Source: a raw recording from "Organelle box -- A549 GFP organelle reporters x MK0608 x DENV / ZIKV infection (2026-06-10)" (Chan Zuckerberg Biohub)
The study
Live A549 human lung adenocarcinoma cells carrying one GFP organelle marker and one mCherry virus reporter were imaged in 3D every 6 h. Wells combine no infection, dengue virus (DENV) or Zika virus with the antiviral MK-0608, which blocks viral genome replication, or its solvent DMSO.

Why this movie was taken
It is one field of many in a collection that allows organelles and virus reporter to be compared across infection and drug conditions; nobody chose it for what it shows. This is well C2: DENV with DMSO, no antiviral. Top left: GFP-TOMM20, mitochondrial outer membrane (maximum projection, perhaps not the cells' whole depth). Top right: label-free phase, one plane. Bottom left: mCherry pAL40, a DENV infection sensor. From general knowledge, not the record, such sensors are anchored in the endoplasmic reticulum and move into the nucleus once cut by the viral protease. Bottom right: merge, GFP green, mCherry magenta. Four frames, at 0, 6, 12 and 18 h after the first; filming began a few hours after virus was added (exact delay and dose not given). Spinning-disk confocal, 0.352 µm per pixel, gamma 0.7, fixed contrast; the brightest parts can saturate. Bleaching, drift and focus are uncorrected. Cells can move, divide or detach unseen between frames.

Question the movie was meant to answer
Over 18 h of filming after dengue virus was added, do the sensor's location and brightness, the mitochondria, or the cells' number and shape change, and if so when and in which cells?

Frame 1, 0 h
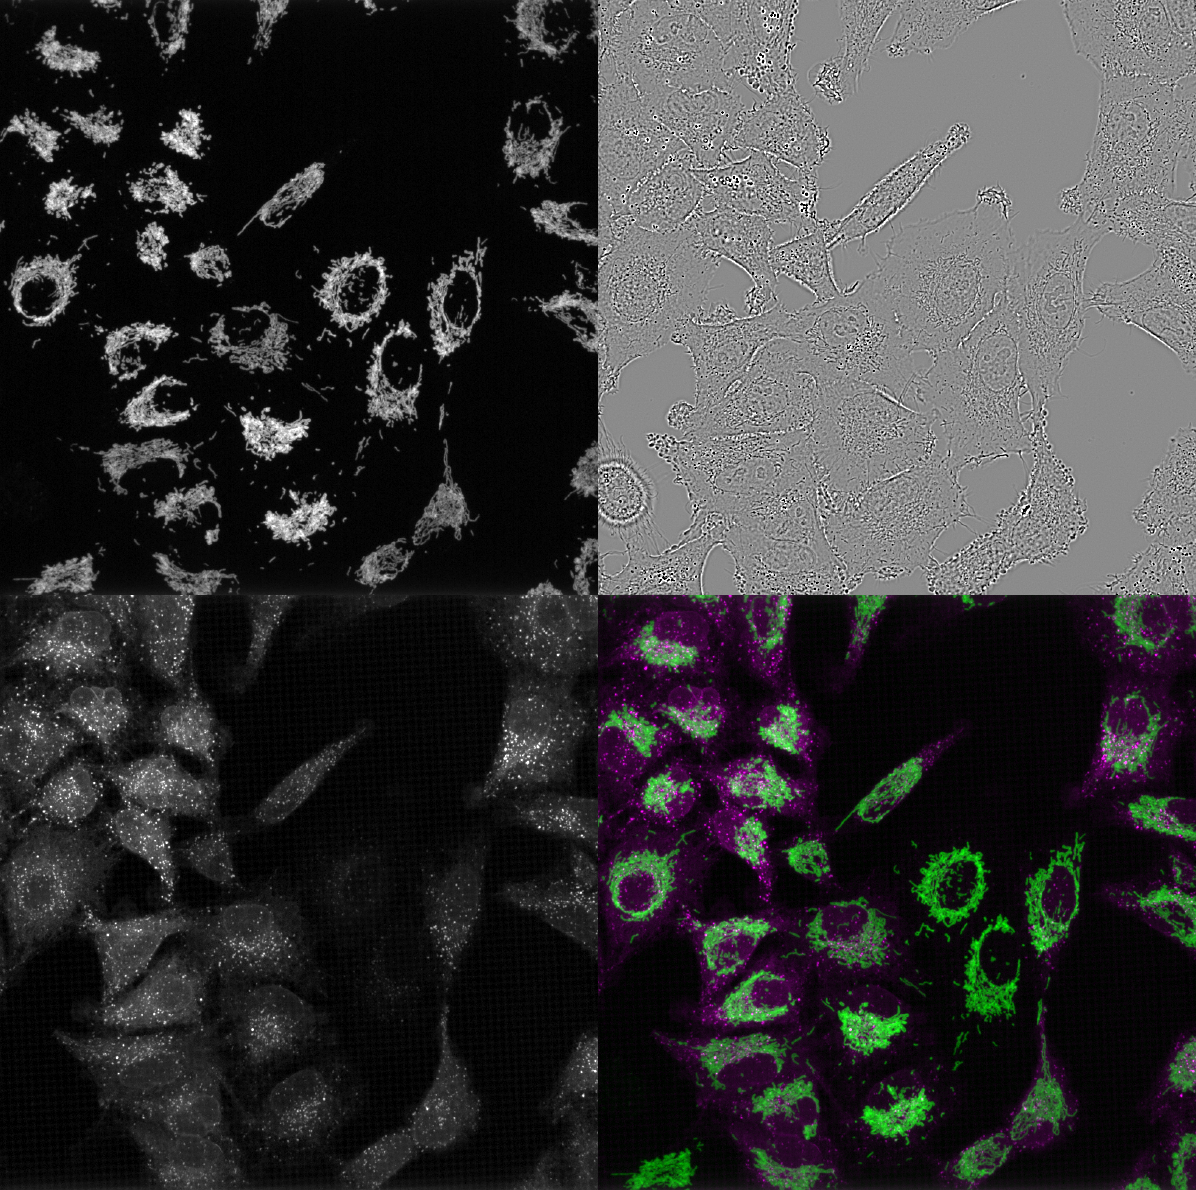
These A549 lung carcinoma cells are the hosts that dengue virus must take over. In other work, the virus enters by endocytosis and its RNA is translated at the endoplasmic reticulum into a polyprotein, which host proteases and viral NS2B-NS3 cut apart; replication then proceeds on remodelled ER membranes. The pAL40 sensor should report that protease by moving from ER to nucleus. GFP-TOMM20 marks mitochondria, which dengue is reported elsewhere to elongate or fragment. With only DMSO present, nothing blocks genome replication.

At this first time point the cells show no clear sign of protease activity. The sensor is spread through the cytoplasm with many bright puncta, perhaps mCherry held in lysosomes or aggregates, and no nucleus stands out strongly; the faint nuclear signal could be ER above or below it or baseline leakage. Expression varies, and two spread cells in the middle of the island have almost none, so they could hide infection. Mitochondria form threads and short rods around or beside the nucleus, densely clustered in some cells and reaching outward in others. Most cells are flat and attached, with open space to migrate into; one rounded cell at the island's edge may be dividing or dying.

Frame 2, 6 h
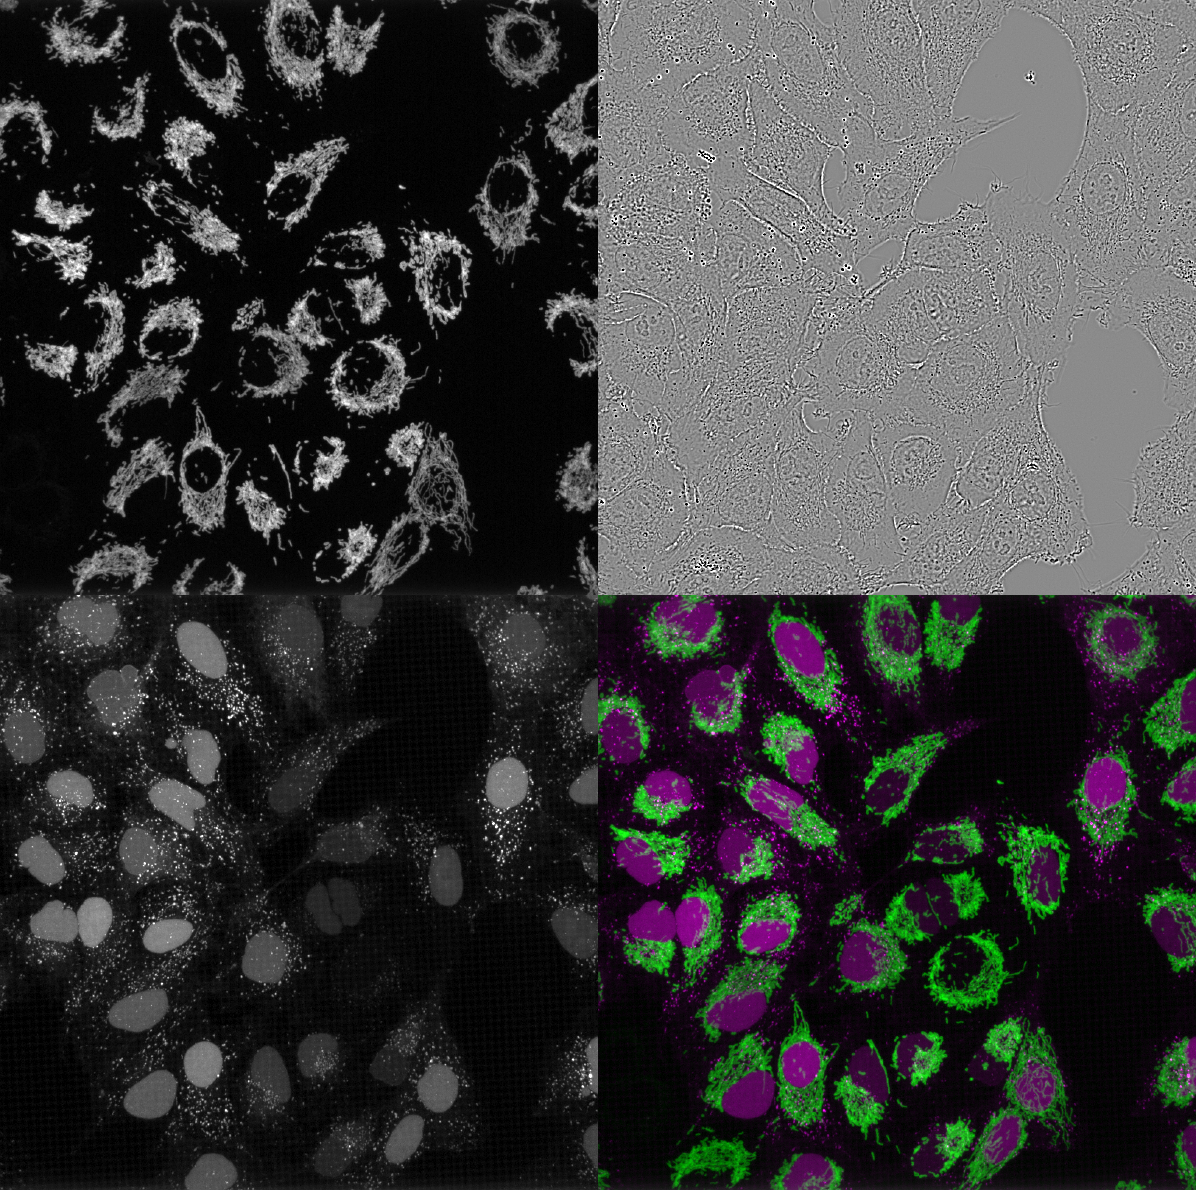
Dengue protease has probably become active in most cells that carry enough sensor to report it. pAL40 mCherry has largely left the diffuse cytoplasmic pool and now fills nuclei evenly, as expected once NS2B-NS3, newly translated at the ER, cuts the sensor from its anchor; a similar ER-anchored reporter began entering nuclei about 8 h after dengue infection in other cells (PMC9640912). Nuclei stay unfilled in uninfected wells of this experiment, which makes virus-independent cleavage unlikely. They also mostly stay unfilled at this time in an infected field given MK-0608, so genome replication probably supplies much of the protease behind this early switch. So many cells switching within one interval suggests infection by the added virus rather than spread from neighbours.

Nuclear brightness differs widely, but it reflects sensor expression as well as cleavage. The spindle-shaped cell and a few along the upper edge keep relatively more cytoplasmic signal, perhaps partly cleaved, and one central cell still has too little sensor to judge. The remaining puncta are probably mCherry in lysosomes or aggregates.

The filled nuclei are mostly oval, but some are notched, lobed or budded. One cell's nucleus was already outlined as lobed by ER sensor before the switch, so odd nuclear shape need not come from protease activity.

The cells are not collapsing: they have spread or moved into about half the open space, and division may have added some. Mitochondria remain threadlike, as full rings in some cells and one-sided crescents in many others, without general fragmentation, so the sensor responds before any obvious mitochondrial damage.

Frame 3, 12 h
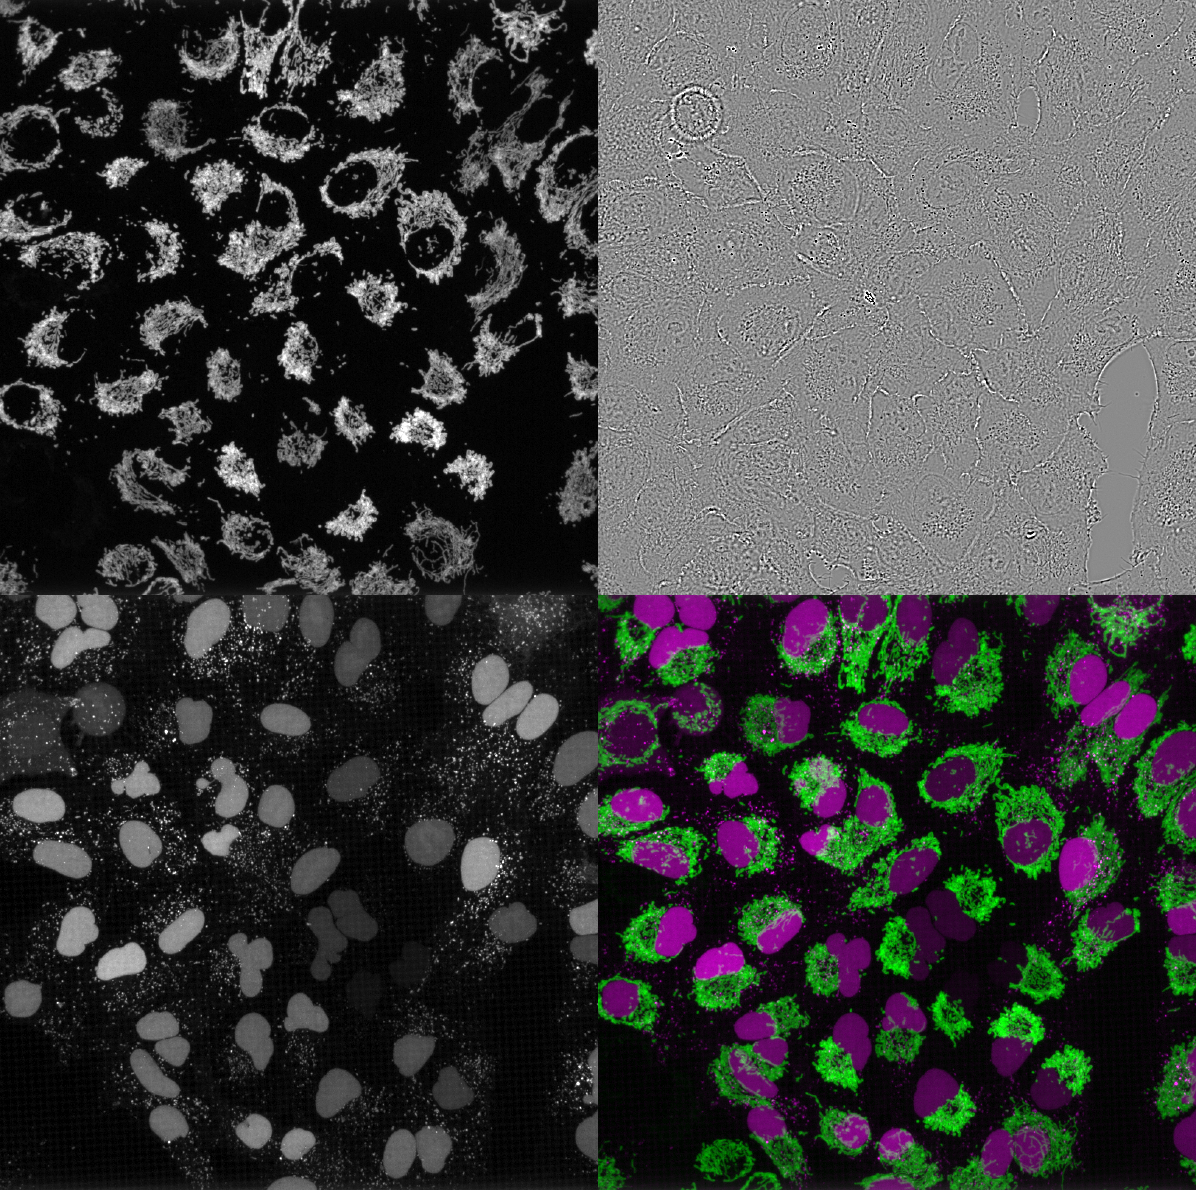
Sensor cleavage continues, and the diffuse cytoplasmic pool is now almost gone from most cells. pAL40 mCherry fills brighter nuclei, with the typical nuclear signal up by about a third, and even some low-expressing central cells now show faint nuclei. Two cells, one large and spread at the upper left and one at the upper right, still have diffuse cytoplasmic sensor, so they may be uninfected or lagging.

Many nuclei are now seen to be indented or lobed, and mitochondria often lie in compact, tangled patches against one side, sometimes in the hollow. Markedly concave nuclear outlines rise from about a fifth to a third, but some belong to touching nuclei. Full mitochondrial rings become somewhat rarer, whereas one-sided patches are about as common as at 6 h. Uninfected cells in this experiment also have lobed nuclei and one-sided mitochondria, so the pairing is not a mark of dengue by itself. In other work, flaviviruses gather ER into a perinuclear replication compartment (PMC10754076) and Zika draws cytoskeleton toward the nucleus (PMC10766649); such a zone could add to the deformation here, but ER is unlabelled, and crowding, the normal centrosome-side position of mitochondria or faulty division could account for it. General fragmentation is still absent.

The layer has nearly closed its gaps and holds more nuclei, so migration and probably division continue. Beside the lagging cell, a rounded cell with sensor throughout could be mitotic or dying.

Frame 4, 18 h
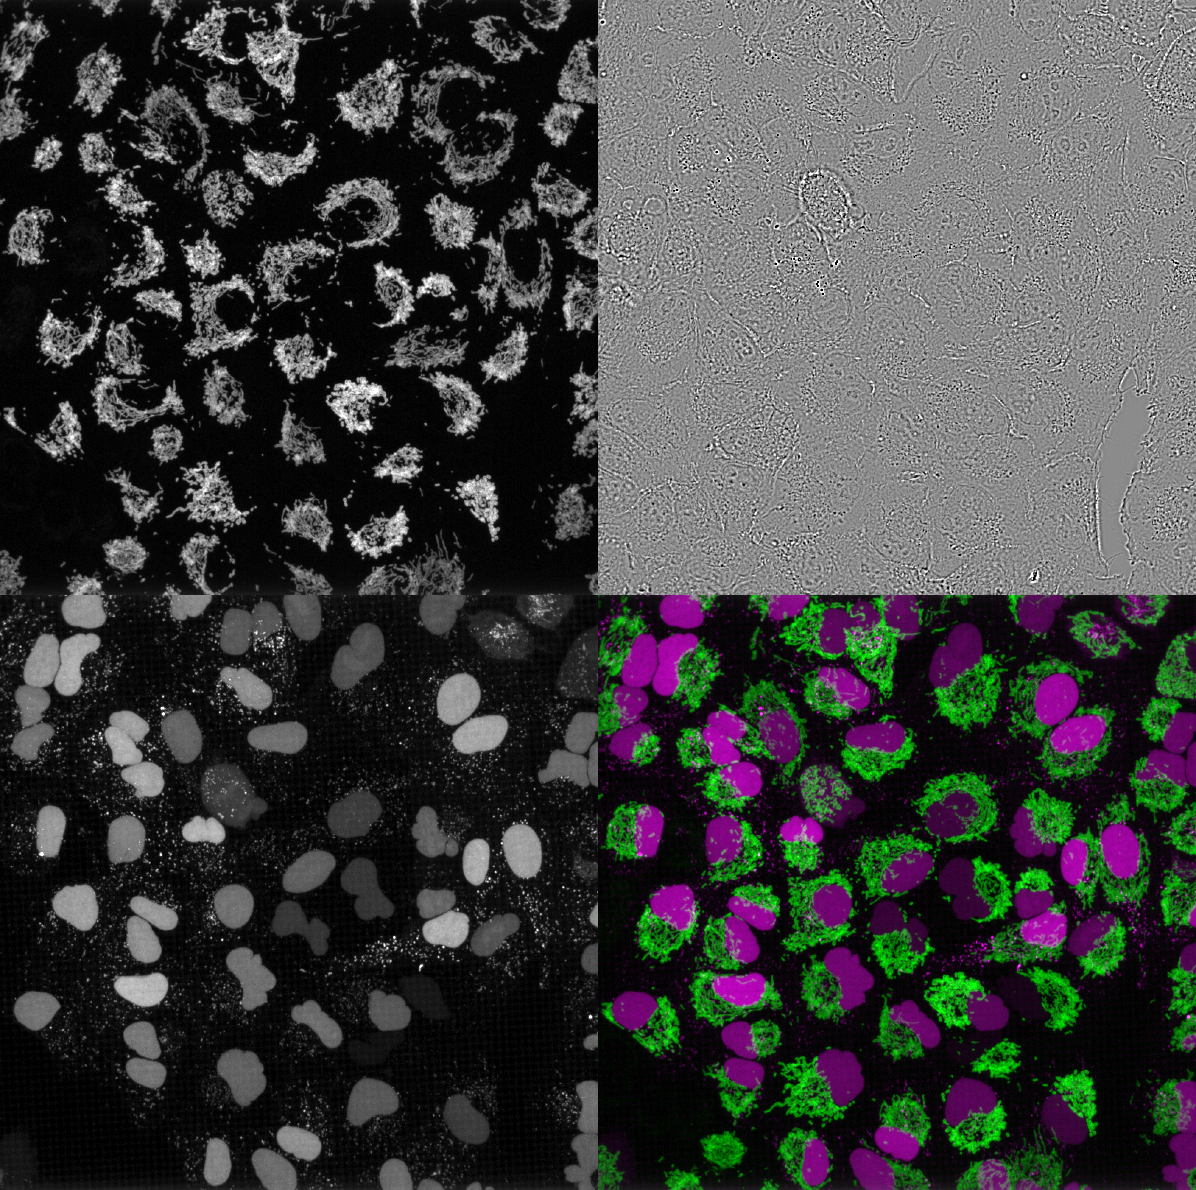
The infection has moved from switching on to consolidating: sensor cleavage looks nearly complete. Nuclear pAL40 mCherry is only slightly brighter than at 12 h, about a tenth in nuclei that can be followed, and the cytoplasm around nuclei hardly dims further, so in most cells the anchored pool has probably been used up and the sensor can say little about further viral growth. A few cells at the upper right still hold diffuse cytoplasmic sensor and may be uninfected or late.

Nuclear and mitochondrial form has changed little across the population: indented or lobed nuclei and one-sided mitochondria are about as common as at 12 h. Individual cells still rearrange. In the middle of the layer, one cell's oval nucleus has flattened as its surrounding mitochondria shifted to one side, and its neighbour's ring has become lopsided. Some mitochondrial patches surround a mitochondria-poor centre, where the centrosome or replication membranes could lie. The mitochondria stay threadlike.

The cells keep closing the last gap without widespread loss. One rounded cell with diffuse sensor and a bulge at its edge could be dying, dividing or the one seen earlier, having moved.

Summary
Dengue virus makes its polyprotein at the ER, and the protease within it probably releases pAL40 mCherry to enter nuclei. At 0 h the sensor lay in the cytoplasm with bright puncta, and no nucleus stood out. By 6 h most cells with readable sensor had filled their nuclei, suggesting that the added virus infected them nearly together. By 12 h nuclei were about a third brighter and the diffuse cytoplasmic pool nearly gone; by 18 h brightness had changed little, probably because little anchored sensor remained. Nuclei stayed unfilled in three uninfected fields of the same experiment, so the switch depends on virus. In a dengue field given MK-0608 it came mostly at 12 to 18 h, so blocking replication delayed but did not abolish it.

Cell form changed less clearly. Lobed nuclei and one-sided mitochondria were present from the start. Markedly indented or lobed nuclei were more common at 12 h than at 6 h, with little further change by 18 h, and full mitochondrial rings became rarer, but one-sided patches did not increase. Uninfected cells show both forms too. Mitochondria stayed largely threadlike. Meanwhile the cells spread, moved and probably divided, nearly closing the layer by 12 h, without widespread loss by 18 h.

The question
The movie answers partly. The sensor's location clearly changes between 0 and 6 h in most expressing cells; nuclear brightness rises by 12 h, then nearly levels off. A few cells keep diffuse sensor, at the upper left and upper right at 12 h and the upper right at 18 h, and very low expressers cannot be judged. Comparison with uninfected and MK-0608 fields assigns the switch to dengue and its early timing probably to genome replication, though only a few fields were compared and another field of this well switched somewhat more slowly. Mitochondria show no general fragmentation and no clear population-wide shift: roughly two fifths to half of scored nuclei have one-sided mitochondria from 6 to 18 h. The rise in indented nuclei by 12 h is modest and partly reflects touching nuclei, and uninfected cells have such nuclei, so it cannot be assigned to dengue. Cell number in the field rises and cells pack together, but division and migration cannot be separated; uninfected layers also fill in.

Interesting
First, the sensor still switches in many dengue-infected cells given MK-0608, only later. Protease translated from incoming genomes may build up slowly, or replication may be incompletely blocked; I think either is plausible. Measuring viral RNA and NS3 per cell alongside the sensor, across more drugged fields, would separate them.

Second, nuclear lobing with mitochondria packed on one side appears in infected and uninfected cells, and one nucleus here was lobed before its sensor switched. Some nuclei at 12 h, especially in the upper left part of the layer, form clusters of unequal lobes or small separate bodies. Faulty division or micronuclei, common in cancer lines, could explain these; a replication compartment might still deepen the indentation. The pairing is clear, a dengue cause uncertain. Labelling ER, double-stranded RNA, DNA and lamins, with nuclear shape scored blind in matched uninfected wells, would test it.

Third, the rounded cells at 12 and 18 h carry sensor throughout. If mitotic, their nuclear envelope would have opened and released cleaved mCherry, so diffuse signal would not mean uninfected. Dying cells could look similar. This is a guess; a DNA marker, a death dye and faster imaging would show whether signal returns to daughter nuclei.

